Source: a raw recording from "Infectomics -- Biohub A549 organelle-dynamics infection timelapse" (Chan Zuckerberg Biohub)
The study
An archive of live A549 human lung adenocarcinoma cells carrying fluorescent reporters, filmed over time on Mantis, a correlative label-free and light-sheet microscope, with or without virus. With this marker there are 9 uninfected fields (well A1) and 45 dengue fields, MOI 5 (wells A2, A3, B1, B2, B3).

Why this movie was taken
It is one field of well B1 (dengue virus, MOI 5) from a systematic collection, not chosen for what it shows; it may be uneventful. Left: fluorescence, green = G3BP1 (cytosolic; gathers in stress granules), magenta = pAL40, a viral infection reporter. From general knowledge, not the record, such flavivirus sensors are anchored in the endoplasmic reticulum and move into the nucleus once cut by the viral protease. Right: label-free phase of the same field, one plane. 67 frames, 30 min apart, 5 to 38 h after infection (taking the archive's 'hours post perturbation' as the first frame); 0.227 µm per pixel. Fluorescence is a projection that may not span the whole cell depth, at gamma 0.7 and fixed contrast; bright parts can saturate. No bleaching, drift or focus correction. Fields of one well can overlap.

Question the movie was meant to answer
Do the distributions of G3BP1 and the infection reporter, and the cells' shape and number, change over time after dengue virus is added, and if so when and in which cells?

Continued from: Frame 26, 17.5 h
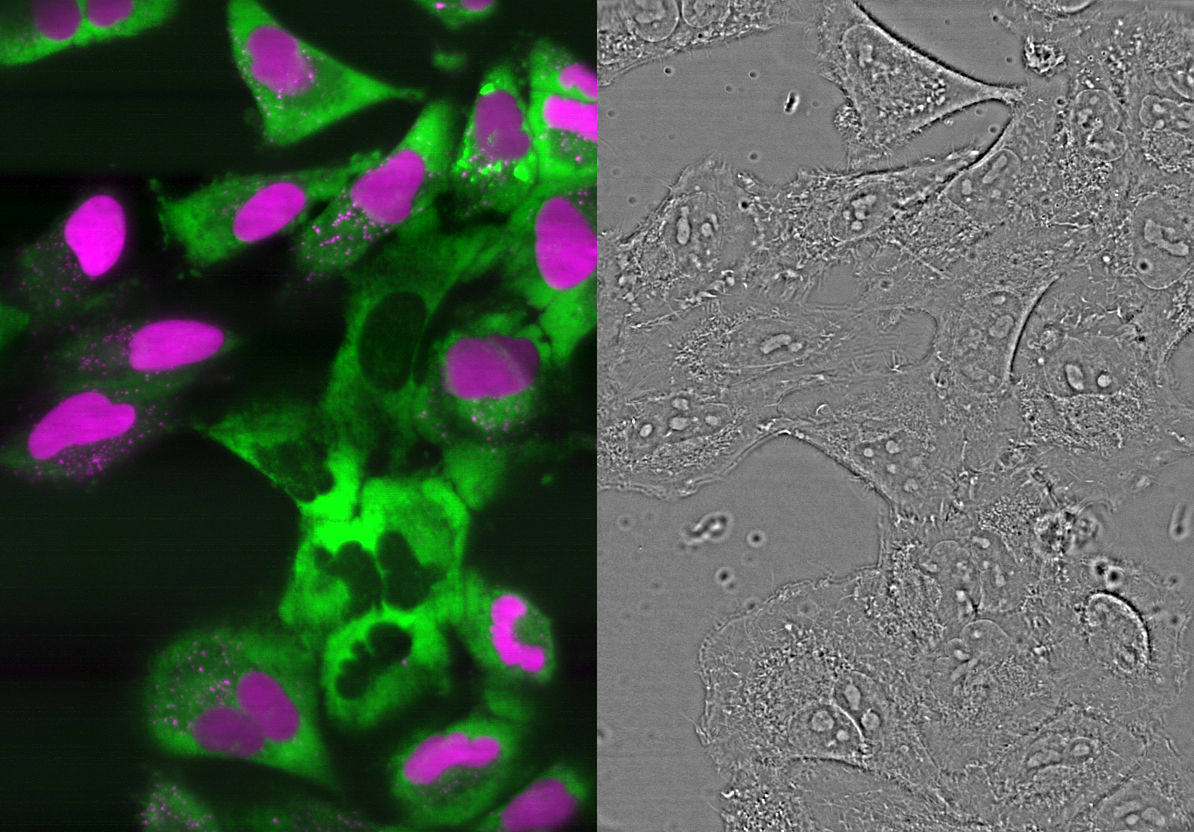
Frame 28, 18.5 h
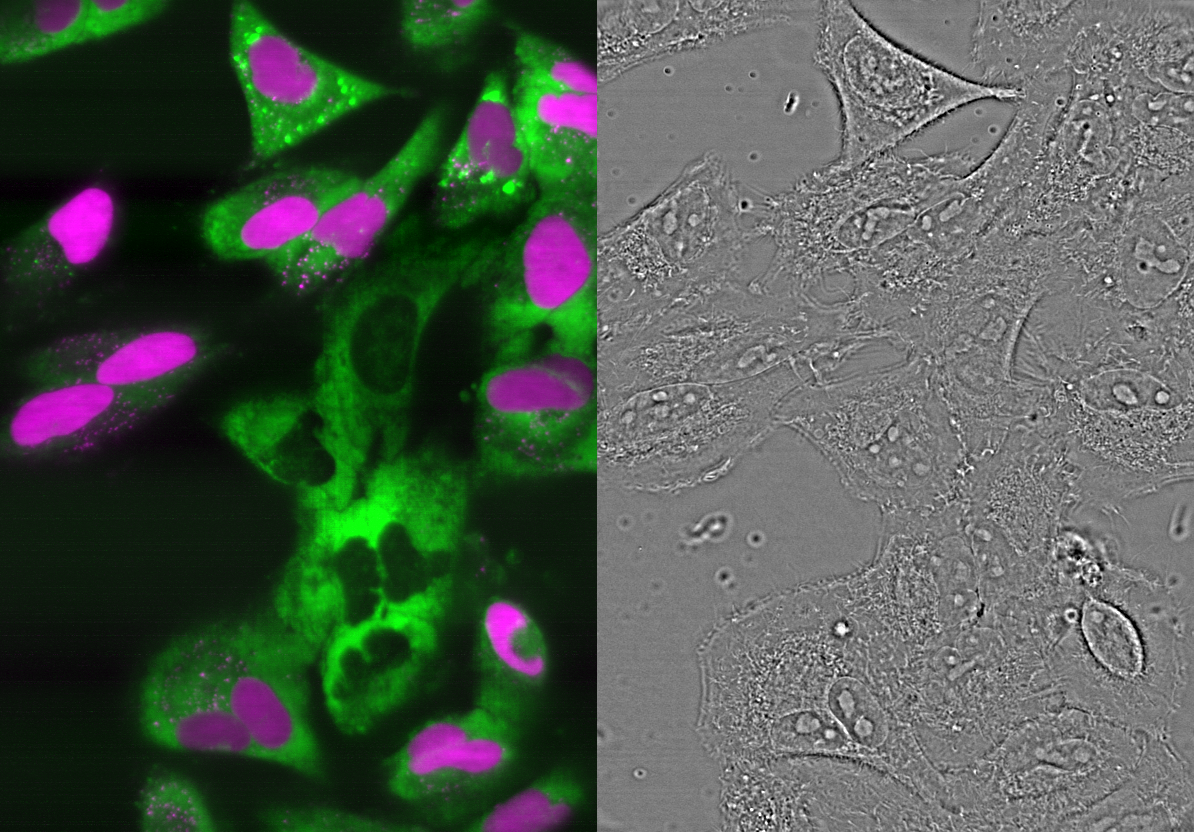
The triangular cell at the top condenses its G3BP1 abruptly, giving the strongest stress-granule candidate so far. Its G3BP1 is still largely diffuse at 18 h, yet by 18.5 h many round bodies fill the cytoplasm around the nucleus. They lie well inside the cell, and phase shows no matching margin blebs, so mRNP condensation after a block in translation initiation is likely. The cell's nucleus already held reporter and did not obviously brighten first. If that reporter reflects cleavage, condensation came after protease activity, but whether dengue triggered it is unknown. The upper-right daughter's bodies gather again below its nucleus, making persistent condensates more plausible there too.

Most other reporter-positive cells, including the brightest on the left, keep G3BP1 diffuse, so nuclear reporter alone does not predict granules. The crescent nucleus and its G3BP1-filled hollow now lie within a closed phase-bright oval, suggesting a raised, compact cell or a cell-in-cell structure rather than a simple ridge.

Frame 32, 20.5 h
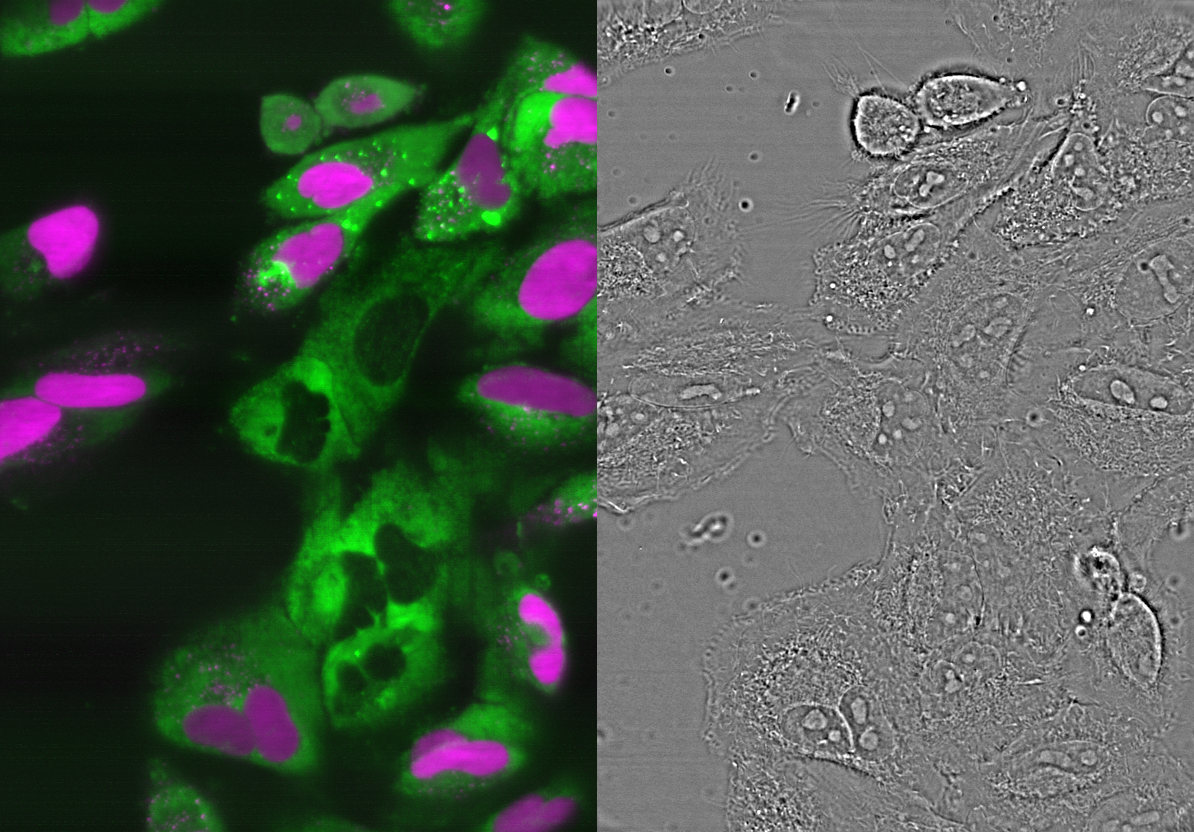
The triangular cell enters mitosis and dissolves its G3BP1 bodies. They are still present at 19 h, but by 19.5 h the cell has contracted and G3BP1 and reporter are diffuse throughout it. It is round at 20 h and two daughters by 20.5 h, with reporter regathering in small central zones, probably re-forming nuclei. In other work, mitosis dissolves stress granules, so this reversibility favours dynamic condensates over fixed aggregates, although rounding out of the light sheet could hide small ones. Whatever blocked translation, if anything did, it did not stop division.

Meanwhile condensation spreads to the reporter-positive pair just below. The lower cell builds a juxtanuclear G3BP1 cluster from 19 h, beside a nuclear indentation; the upper gains scattered bodies by 20 h that persist. Both nuclei were already reporter-positive, so granules again follow nuclear reporter. The upper-right daughter keeps its bodies. The G3BP1-rich, reporter-dark cells form no comparable granules, but the bright left-hand nuclei also lack them, so the link is incomplete.

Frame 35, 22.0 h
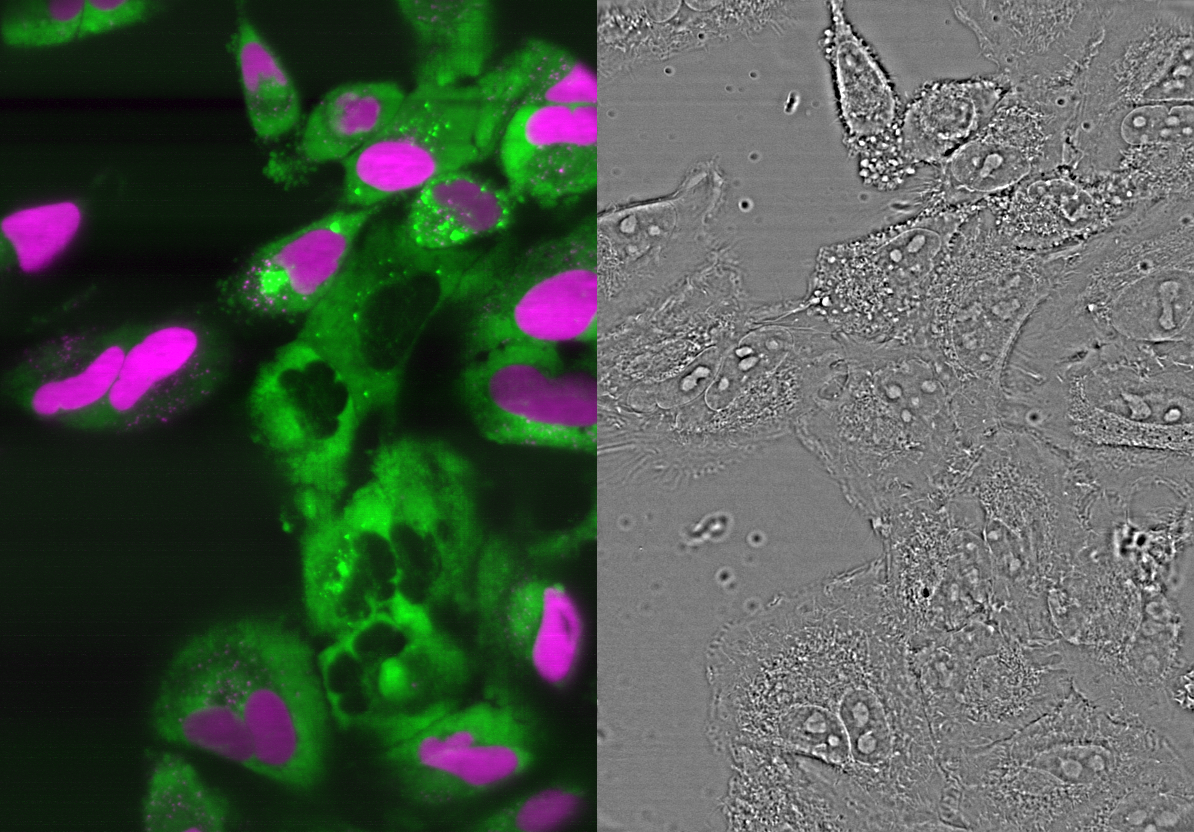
G3BP1 condensation now extends, weakly, to reporter-dark cells. Small G3BP1 bodies appear beside the lobed nuclei of the lower cluster by 21.5 h and persist at 22 h, and a few fine dots lie in the central dark cell. These cells have almost no sensor in any compartment, so their dark nuclei do not show that protease is absent; they may be infected like their neighbours, or respond as bystanders. Material from overlapping cells could also contribute.

The triangular cell's daughters regain nuclear reporter, consistent with re-import, but their G3BP1 stays mostly diffuse 1.5 h after division. The G3BP1 spots at one daughter's trailing end match phase blebs, so they are not granules. The reporter-positive pair below keep their bodies, while the upper-right daughter contracts around many of its own.

On the left, two bright nuclei swing from side by side to end to end. They belonged to separate cells before they met near 18 h, so the likely reading is two cells sliding closely over each other, although fusion cannot be excluded while their outlines overlap. The crescent nucleus opens as its phase-bright oval fades, favouring a raised cell that flattened over a lasting cell-in-cell structure.

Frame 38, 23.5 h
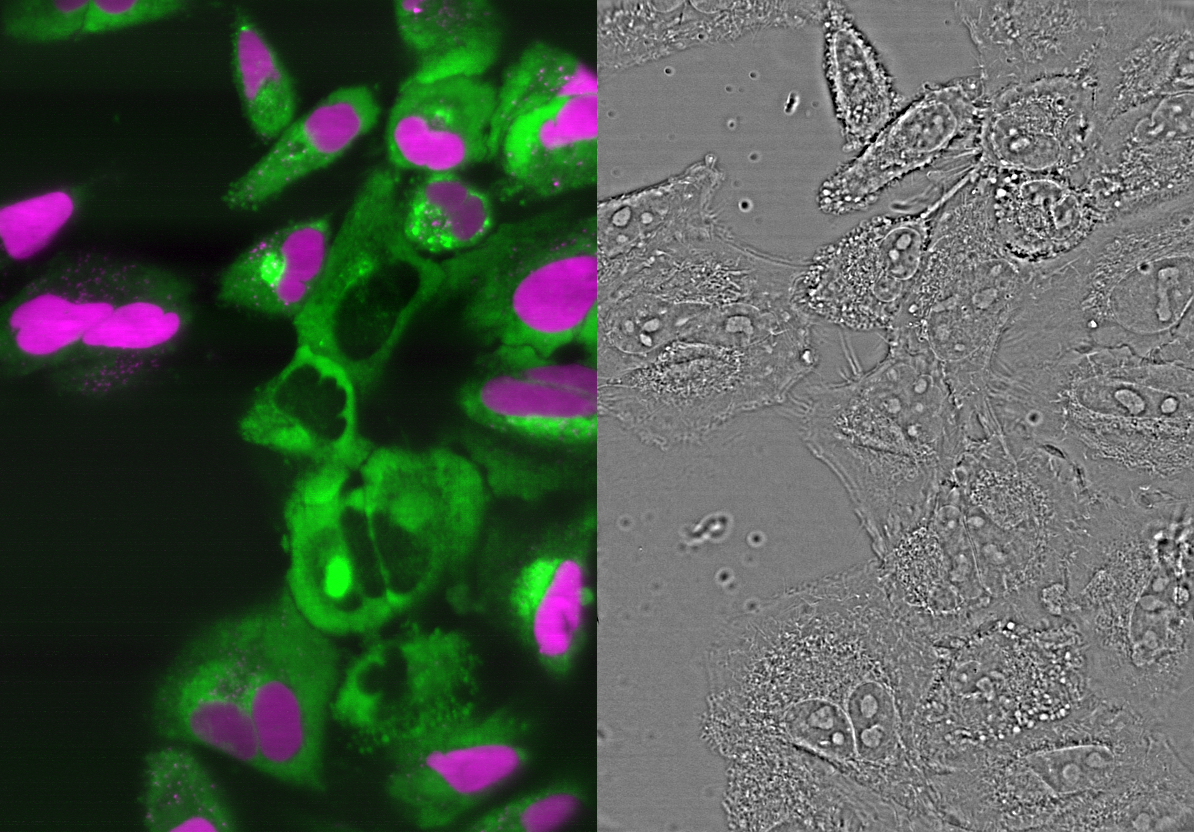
A reporter-dark cell at the bottom of the lobed cluster contracts between 23 and 23.5 h, its G3BP1 breaking into marginal knobs as its surface turns coarsely beaded in phase. This resembles the blebbing that preceded death at 14 h, so early apoptosis is possible, but so is a reversible contraction. It carries almost no sensor, so whether protease was active in it cannot be told.

In the lobed cell above, the small G3BP1 bodies give way by 22.5 h to one smooth, large body that persists. Granules may have coalesced, though cytoplasm trapped in a nuclear fold would look similar. The central dark cell's scattered dots fade, leaving a fine juxtanuclear cluster by 23.5 h, so its condensation remains weak. The reporter-positive pair diverge: the lower cell keeps its juxtanuclear cluster, whereas the upper cell, with one of the brightest nuclei, loses most of its scattered bodies from 22.5 h and retains a few beside an indenting nucleus. Condensates can therefore disperse without mitosis.

The left-hand nuclei turn around each other again and end end-to-end, surrounded by reporter puncta, as two closely overlapping cells would. They remain intensely reporter-positive without visible G3BP1 granules, but these cells hold little G3BP1.

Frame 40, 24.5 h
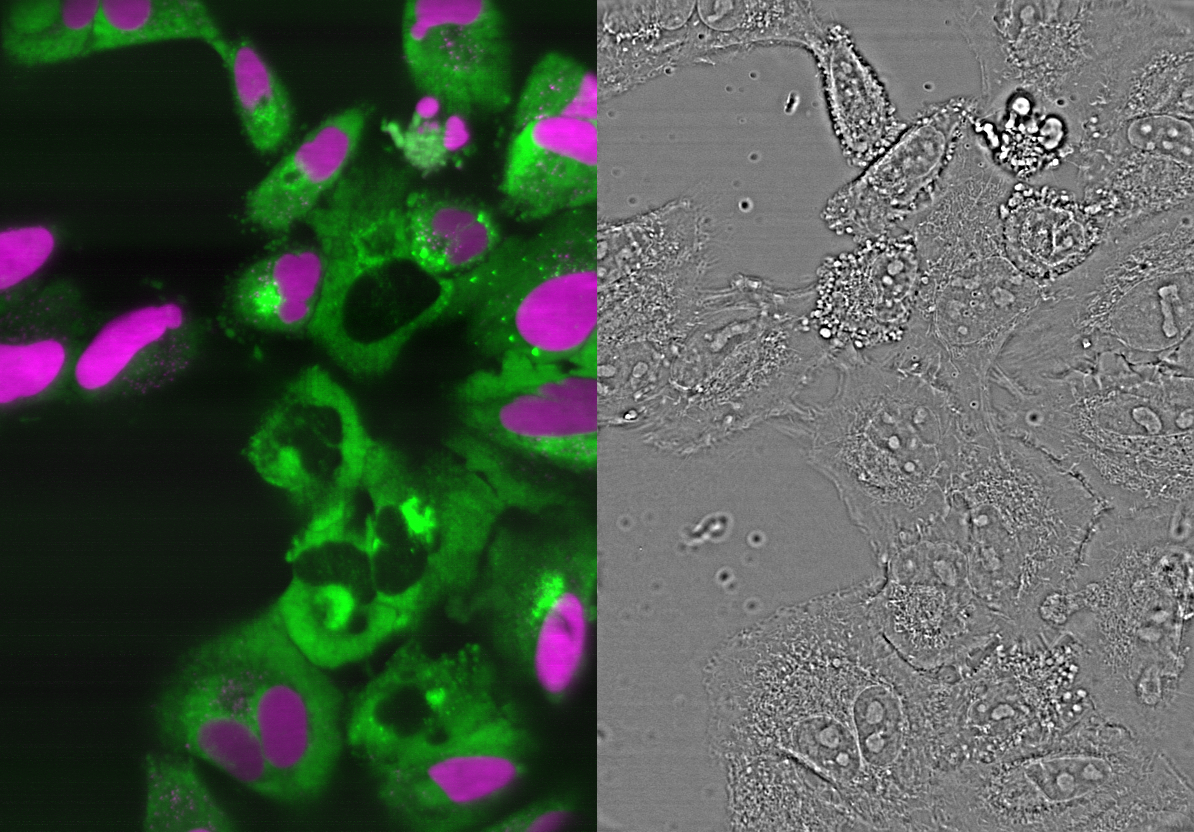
The upper cell of the formerly granule-bearing pair dies, probably by apoptosis. It contracts into phase-bright blebs by 24 h. By 24.5 h it is a shrivelled remnant with reporter in separate round bodies, suggesting nuclear fragmentation. It had held G3BP1 bodies from 20 h and lost most of them before collapsing, and its nucleus was strongly reporter-positive. This differs from the abrupt signal loss at 14 h. Infection is likely in this cell, but that it caused the death is unproven.

G3BP1 also condenses quickly in a reporter-dark cell. The right-hand cell of the lobed cluster changes from diffuse to many bodies by 24 h, which give way to one bright juxtanuclear clump with few satellites. Stress-granule assembly and coalescence are likely; with so little sensor, the cell's infection status is unknown. Scattered bodies also appear beside the large reporter-positive nucleus at right.

The bottom cell re-expands with small G3BP1 bodies near its nucleus, favouring reversible contraction over early death so far. The pair cell with the juxtanuclear cluster now blebs heavily. The bright left-hand nuclei move apart by 24.5 h, as expected of two cells that had overlapped.

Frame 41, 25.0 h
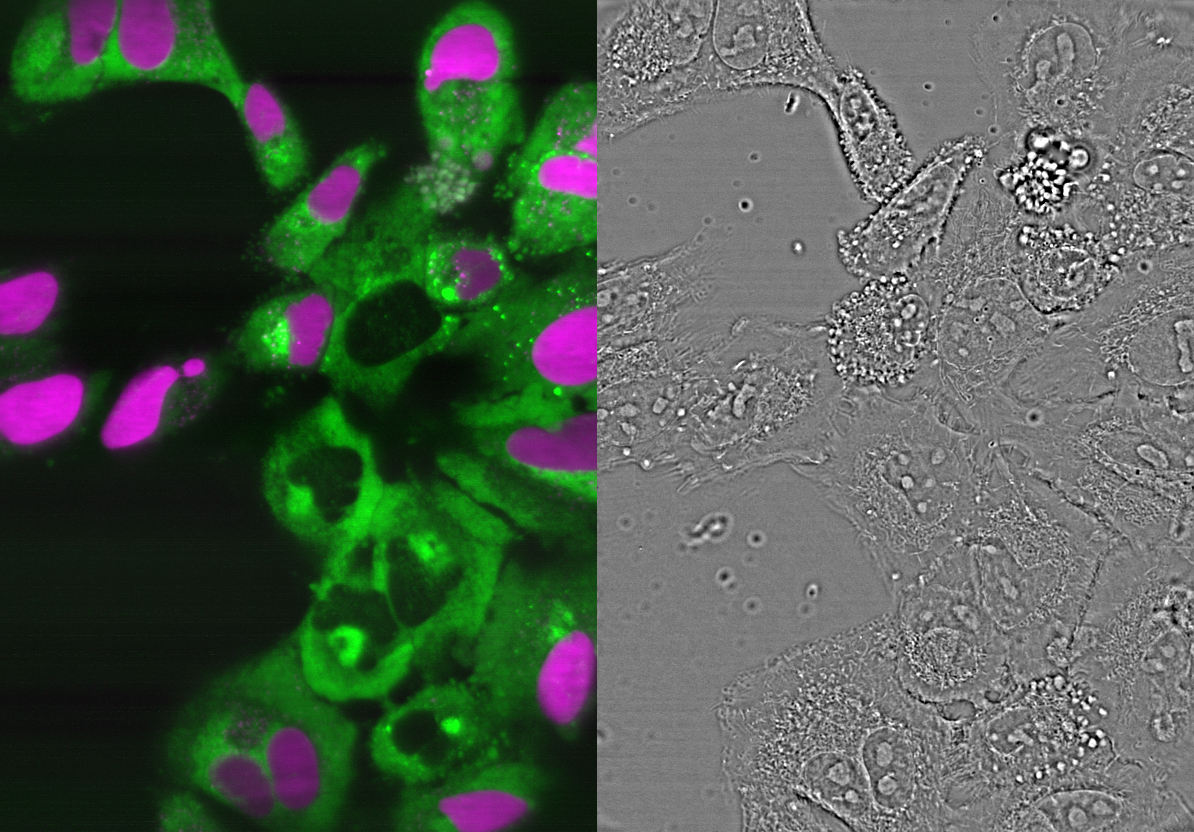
The dying cell's remnant now loses its soluble contents: the round reporter-filled bodies and residual G3BP1 seen at 24.5 h fade to faint puncta, while its blebs stay refractile in phase. Membrane permeabilisation after apoptosis (secondary necrosis) is likely.

On the left, an intensely reporter-positive nucleus pinches its terminal knob into a small round body on a thin neck. The body stays filled with reporter and the cell remains spread, so a nuclear bleb or nascent micronucleus is likelier than apoptotic fragmentation. Stretching during migration may drive it; a link to infection is a guess.

G3BP1 condensates diverge among reporter-dark cells. The right-hand lobed cell's bright clump shrinks and dims within 30 min, suggesting partial disassembly, though movement out of focus is possible. The bottom cell instead holds one larger, rounder juxtanuclear body, consistent with coalescence, but it looks more compact and still beaded, so its recovery is less secure than I suggested. The blebbing pair cell keeps its cluster.

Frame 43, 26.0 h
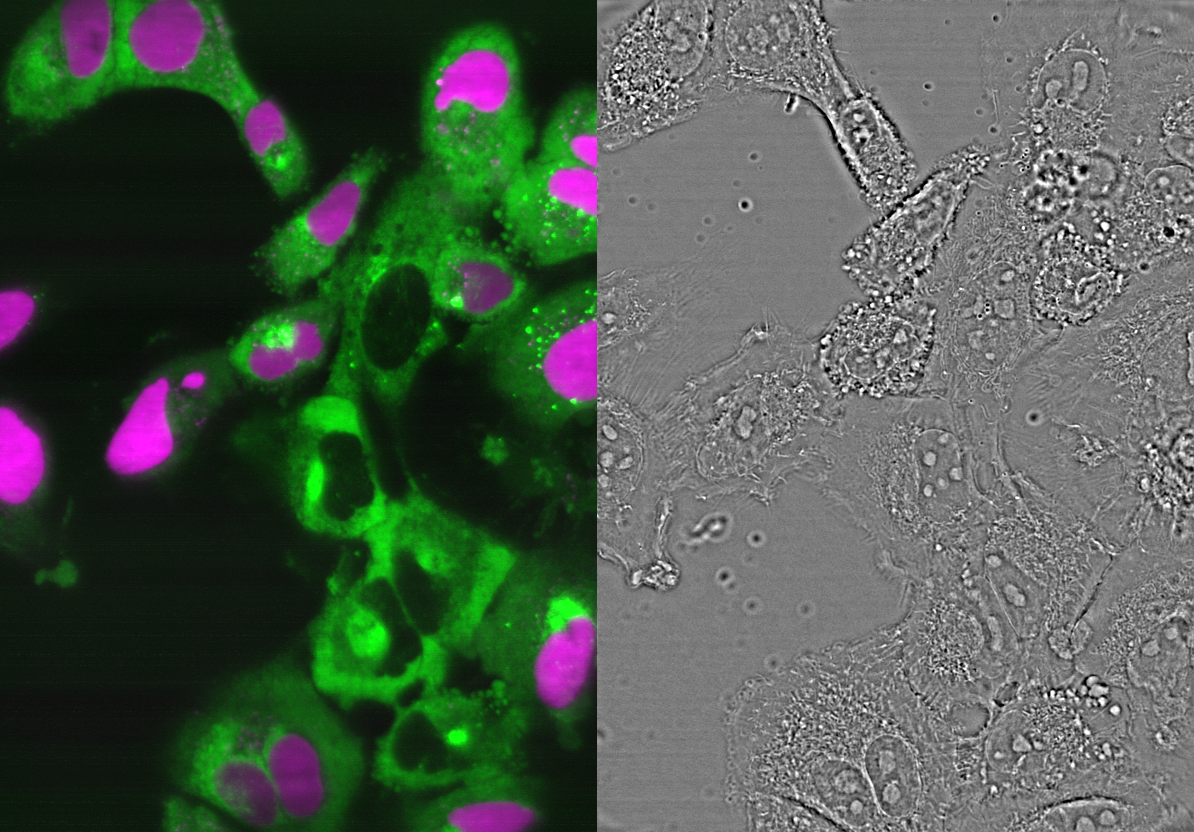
Another reporter-positive cell at the right edge probably dies by lysis. Its nucleus still holds reporter at 25 h, but by 25.5 h the reporter is gone, leaving a faint, nucleus-like ghost beside retraction fibres. By 26 h only a small clump and phase-dense debris remain, resembling the abrupt loss at 14 h. This is the non-dividing cell whose nucleus doubled its reporter by 8.5 h, so an early protease signal preceded death by about 17 h; the order alone does not show cause. Retraction out of the field could hide some of the cell.

G3BP1 condensation strengthens in several reporter-positive neighbours: scattered bodies become clearer around two right-hand nuclei, and a juxtanuclear cluster enlarges beside a third. The compact granule-bearing cell instead loses many of its bodies, suggesting assembly and disassembly remain dynamic. In the blebbing pair cell, the nucleus folds around its cluster; whether the cluster or cell contraction bends it is unclear. The upper lobed cell's smooth G3BP1 patches reshape with the cell, favouring thick cytoplasm over granules.

The small nuclear body on the left now looks separated and retains reporter, consistent with a micronucleus enclosed by an intact membrane, though a thin bridge may remain.

